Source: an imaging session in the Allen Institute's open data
# A few degrees of gaze change which neurons answer a new picture

In one mouse, two neurons in primary visual cortex answered the same photograph, but they mostly took turns. One responded for several flashes while the other was quiet. Then they swapped, although the picture had not changed. The eye had moved by a few degrees.

These two were an extreme case of something common in the circuit. On the mouse's first day with a new set of pictures, each picture had its own small group of excitatory cells, and eye position helped select which members of the group responded. Eye movements were also followed by extra activity on the next flash, more than half as large as the extra activity that marked a real change of picture. The mouse was being paid to detect those changes, and it missed most of them, even though the cells identified the new picture almost every time.

## The circuit and the experiment

Layer 2/3 of primary visual cortex (V1) receives input from layer 4 and the thalamus and passes its output to higher visual areas. Each of its excitatory neurons responds to particular features in a small part of the retinal image, its receptive field. Here 302 such neurons were imaged 175 µm below the surface, in a patch about 350 by 400 µm, in a four-month-old male mouse. They expressed the calcium indicator GCaMP6f. Responses are given as percentage rises in fluorescence after removing the glow of the neuropil, the surrounding mesh of axons and dendrites.

The experiment was the Allen Institute's change-detection task. A photograph flashed for 250 ms every 750 ms, and the head-fixed mouse earned water by licking when a different photograph appeared. The hour held 4,613 flashes, 335 changes and 185 omitted flashes. The mouse had learned the task with other pictures and had never seen these eight.

It ran for 88% of the hour, typically at 28 cm/s. It also made 883 rapid sideways eye movements, or saccades, about 15 a minute, with a median size near 6°. The eye camera was not calibrated, so all angles here are approximate.

The basic picture code was sparse. Eighty-one cells (27%) gave a reliable average response above 2% to at least one picture, and 72 of them did so for only one. That makes 91 pairings of a cell with a picture, with 2 to 22 cells per picture. Counting cells that passed only on the first flash after a change raises the total to 129 (43%), and about half of all cells passed a lower bar of 1%. The population identified the picture on 95% of single held-out flashes, against a chance level of one in eight. No cell responded reliably to an omitted flash. This agrees with earlier work, in which fewer than 1% of excitatory cells answered omissions among novel pictures (Garrett and colleagues, 2020).

## Eye position helps select the responding cells

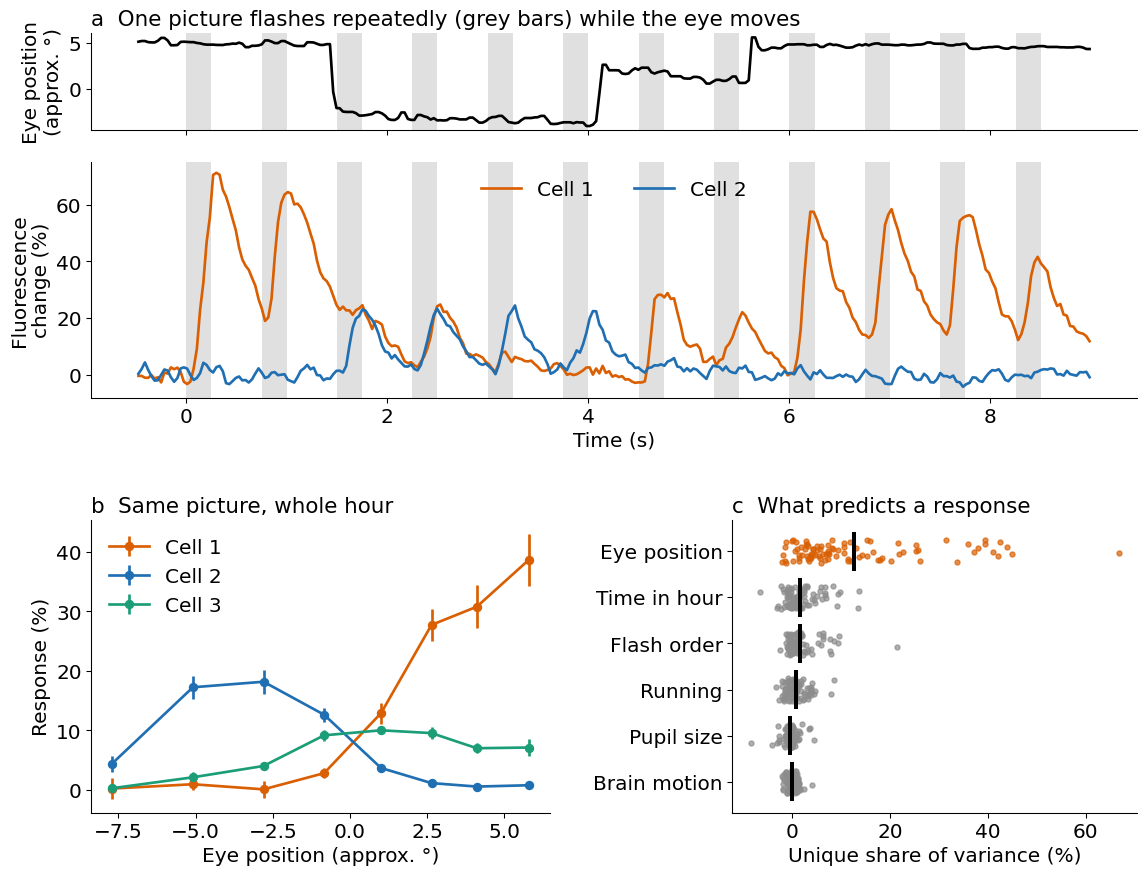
*Two strongly affected cells during twelve flashes of one picture (a), and three cells' responses to that picture over the hour (b). In c, each dot is a cell–picture pairing and the bars are means.*

Some cells had sharp preferences for eye position. Over a shift of about 3.5°, the first cell in the figure went from a 3% response to a 28% response, while the second fell from 13% to 1%. A third preferred the middle of the range. All this happened within the roughly 12° that contained nine tenths of the eye's positions.

Eye position improved the prediction of held-out responses in 76 of the 91 pairings, involving 67 of the 81 cells. It explained on average 13% of flash-to-flash variance that no other measured factor could explain. The median was 7% and the maximum 67%. Running uniquely explained about 1%, and pupil size and brain motion essentially nothing. Slow change over the hour was the nearest rival, explaining 10% when taken alone, but it overlapped heavily with pupil size. All measured factors together explained 29%, so most of the variability remains unaccounted for.

Running was a serious alternative, because the eyes and legs moved together. The eye jumped one way when the mouse sped up and the other way when it braked, a rule that held for 88% of saccades. Yet eye position still explained 11% of variance when the mouse was running steadily above 20 cm/s. Head-fixed mice are known to make saccades together with attempted head turns (Zahler and colleagues, 2021), so these may have been fragments of whole-body orienting movements.

The probable mechanism is simple. A saccade slides the picture across the retina, moving an edge or texture into one receptive field and out of another. Two observations favour this over an internal signal of where the eye points. First, the cells revealed eye position when a picture was present (a correlation of 0.75 between estimated and true position) but hardly at all when the flash was omitted (below 0.2). That argues against a signal that drives the cells by itself, though not against one that scales their visual responses. Second, four of the nine cells that answered more than one picture had opposing eye-position preferences for different pictures, which a fixed scaling could not produce. Receptive fields were not mapped, so this remains an inference.

The code for picture identity was therefore only partly tolerant of gaze. A readout trained with the eye toward one end of its range was 96% correct there and about 60% correct toward the other end, some 8° away.

## Cells that prefer the same gaze act together

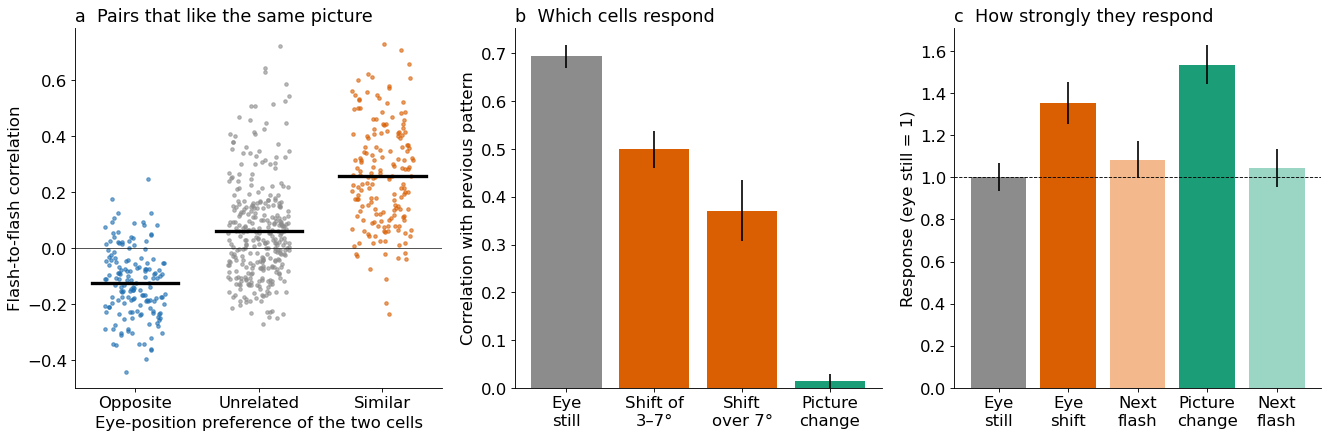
*Correlated variability in pairs of cells (a). The pattern (b) and size (c) of the population response after eye shifts and picture changes. Error bars are 95% intervals.*

Across repeats of one picture, the 644 pairs of cells that responded to it had a mean correlation of only 0.06. That small number concealed opposing teams. Pairs with similar eye-position preferences correlated at 0.26, and pairs with opposite preferences at about −0.12, on flashes that had not been used to establish the preferences.

Accounting for eye position abolished the negative correlations, whereas accounting for running and pupil size left most of their strength. Cells that appear to compete therefore need not inhibit each other. They may just need the picture in different places.

The positive correlations were only partly explained. They fell to 0.16 once eye position was accounted for, and to 0.10 once all measured factors were. The remainder could reflect common input, connections between similarly tuned cells, or eye movements too fine for the camera.

These teams were scattered through the tissue. Correlation did not depend on the distance between cells, and it was unchanged when close neighbours, whose light can mix, were excluded. Cells preferring the same picture lay 180 µm apart on average, against 181 µm by chance.

## A saccade partly imitates a change of picture

The first flash of a different picture drew a response 1.54 times that to a repeat seen with a still eye. By the second flash the ratio was already 1.04. Fast adaptation thus ran its course in a single flash. The usual explanation is that synapses carrying the repeated picture weaken, while a different picture arrives through rested ones. Models built on such synaptic depression reproduce neural adaptation and part of the pattern of errors that mice make in this task (Hu and colleagues, 2021).

A similar surge followed movements of the eye. On 420 repeats that followed an eye shift of more than 3°, the response was 1.35 times the usual size, and it subsided by the next flash. With gaze, running, pupil, licking and time in the session taken into account, the boost was 31% (95% interval 25–38%), compared with 53% (47–59%) for a real change. A measure that emphasises large, abrupt calcium events gave bigger ratios, about 2 for an eye shift and 3 for a change.

The boost was similar for the two saccade directions, although one came with braking and the other with acceleration. It also depended largely on the picture. Among the responsive cells, 60–80% of it came from those that preferred the picture on display, and saccades on a blank screen added only about a tenth of a normal flash response. Both figures depend on how much neuropil glow is removed.

One might expect that a saccade simply hands the picture to rested cells, but that cannot be the whole story. Cells that had been at least about as well placed before the saccade also responded more than their gaze preference predicted, by roughly 30%. And the boost grew only modestly with the size of the shift, from about 20% at 1–3° to 30–40% beyond 7°.

Two mechanisms remain plausible. Adaptation may reside in input synapses with fine spatial selectivity, so that even a small shift recruits fresh inputs to the same cell. In keeping with this, an eye shift added nothing detectable when the picture also changed (40 flashes). Alternatively, a signal accompanying the saccade may briefly amplify visual responses, which would explain why no boost was seen when an omitted flash delayed the next picture (21 flashes). Mouse V1 is known to receive a non-visual saccade signal from the pulvinar, a thalamic nucleus (Miura and Scanziani, 2022), and the neuropil here brightened after saccades on a blank screen, by about 40% of its response to a flash. This session cannot decide between the two.

The pattern of activity distinguished saccades from changes much better than its total did. Successive flashes evoked patterns that correlated at 0.69 with a still eye, 0.37 after shifts of more than 7°, and 0.01 across a picture change. A detector of total activity, set to catch 80% of changes, would also have fired on 76% of repeats after an eye shift and 59% of those with a still eye. A detector comparing successive patterns would have fired on 11% and 3%.

The mouse was rarely fooled. It began licking on 7 of 303 eligible flashes after eye shifts (2.3%), against 0.8% with a still eye and 27% after real changes. Six of those seven followed saccades in the braking direction, so it may already have been preparing to lick.

## Each cell keeps its place in time

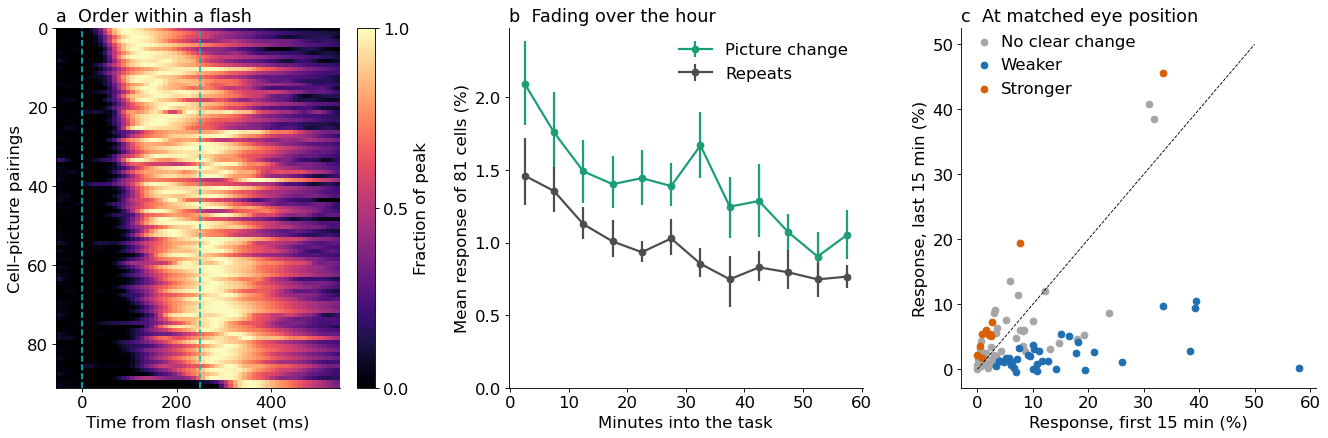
*Response time courses (a), ordered using separate trials; dashed lines mark the flash. Population response through the hour (b). Early and late responses of each pairing at matched horizontal eye position (c).*

The cells responded in a consistent order. The median pairing reached half of its peak 116 ms after flash onset, and the middle 80% spanned 71 to 184 ms. The fastest took about 50 ms. One cell waited until the picture had disappeared, reaching half its peak at about 310 ms. These times include the rise of the indicator, and they are averages over hundreds of flashes sampled every 32 ms.

The order was nearly identical in interleaved sets of trials (rank correlation 0.99) and held between the first and second half-hours (0.87). Timing seemed to belong to the cell more than to the picture. In the few cells that answered more than one picture, timing typically differed between pictures by less than 20 ms, against 48 ms for randomly matched responses, although some differed by 50 ms or more.

A likely explanation is that each cell has a stable mix of brief and sustained inputs, or of direct and locally relayed ones. Differences in calcium handling could contribute too. An average order does not show that early cells drive late ones.

## Responses fade over the hour, but unevenly

The response of the 81 cells fell by 43% from the first quarter-hour to the last. Responses to changes faded by a similar proportion, so their advantage over repeats survived. Identification of the picture slipped only from 98% to 93%.

Part of the decline went with a drift of the eye. Between the first and second quarters, average gaze moved about 3° sideways and nearly 2° vertically, and allowing for this roughly halved the steep early drop. With both directions of gaze and running speed taken into account, the decline was steadier, but it still reached 30–40% by the last quarter.

The cells did not all weaken together. At matched eye position, 36 pairings became reliably weaker, 11 became stronger, and 44 showed no clear change. The strongest early responder fell from 58% to essentially zero, while another rose from 33% to 46%. By the end of the hour a partly different set of cells dominated the recorded response.

Other simple explanations fall short. Resting fluorescence fell by only 3% in the median cell, which argues against bleaching. Calcium events on a blank screen were more frequent after the task than before it, at 1.1 against 0.7 per cell per minute. The pupil grew by 35% in area, which argues against drowsiness. The neuropil response, which should be fairly insensitive to small changes of focus, also fell, by 33%.

The decline may be the beginning of familiarity. Familiar pictures are known to evoke weaker and more selective responses in these neurons than novel ones (Garrett and colleagues, 2020), and V1 responses can diminish within a single session of repeated stimulation (Chaloner and Cooke, 2022). Growing inhibition or lasting depression of heavily used synapses could each do this.

That reading is a guess, because no familiar pictures were shown for comparison. The mouse was also becoming less responsive, reporting 44% of changes in the first quarter and 18% in the last. The tissue drifted about 18 µm sideways, which was corrected, and any accompanying drift in depth could have exaggerated the changes in individual cells.

## The cells identify pictures that the mouse ignores

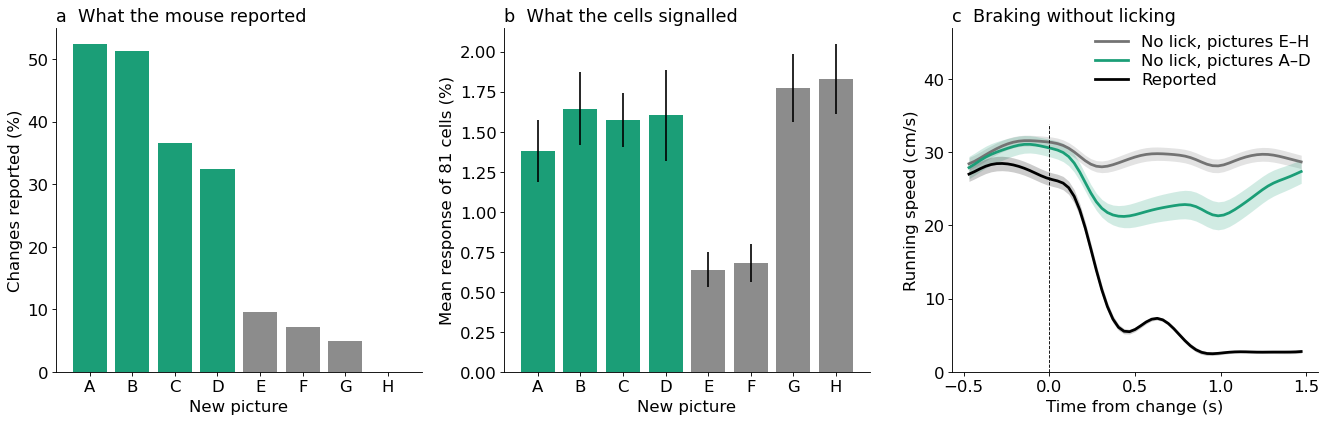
*Pictures are lettered in order of how often the mouse reported them. Error bars in b are 95% intervals, and shading in c shows standard errors.*

The mouse was cautious and slow. It reported 80 of 330 scored changes (24%), with a median delay of 0.61 s, and licked on only one of 48 sham changes. Success depended strongly on the incoming picture. Changes to the four best-reported pictures were reported 43% of the time, and changes to the other four only 5%. This split, drawn from the results themselves, appeared in both halves of the session. The outgoing picture mattered too: a favoured picture was reported 54% of the time when it replaced a neglected one, and 29% when it replaced another favoured one.

Weak input could explain two of the neglected pictures, E and F, which evoked less than half the response of the others. It is a poor explanation for G and H. These drove the responsive cells about as strongly as the favoured pictures did, yet the mouse reported G on 2 of 41 occasions and H on none of 41. Across the eight pictures, response size and report rate were only weakly related (correlation 0.22). The large-event measure, on which H fell below average but G did not, gave a closer relation, 0.70, though eight pictures are too few to establish it.

On missed changes, the population still identified the new picture 98% of the time. Responses were 18% larger on reported changes than on missed ones, but the difference shrank to 3% (give or take 16%) once picture, time and behavioural state were taken into account. The neuropil retained a difference of 10% and the large-event measure one of 31%, so some link between response strength and choice remains possible.

Some missed changes clearly reached the motor system. Twenty-eight were followed by a lick that came just too late. Even with no lick, the running mouse slowed by 9 cm/s after changes to the four favoured pictures, against 2 cm/s for the neglected pictures and 1 cm/s on ordinary repeats.

The limit on performance therefore probably lay beyond this patch of cortex, in how its output was weighed and in the threshold for licking. Perhaps a readout trained on the old pictures happened to suit only half of the new ones. The patch also sees only a small part of each photograph, and the mouse may have relied on other parts.

## What this session adds

These results come from one imaging plane in one mouse that ran almost constantly, and they are correlational. Within those limits, they show a circuit whose response to a picture depends on where the eye points, probably because that sets where the picture falls on the retina. Shifts of a few degrees exchanged some of the active cells and created groups that rose and fell together, and on average a shift brought a brief surge resembling the response to a change. Any area that uses these cells to detect changes in the world must allow for the changes that the animal makes with its own eyes.

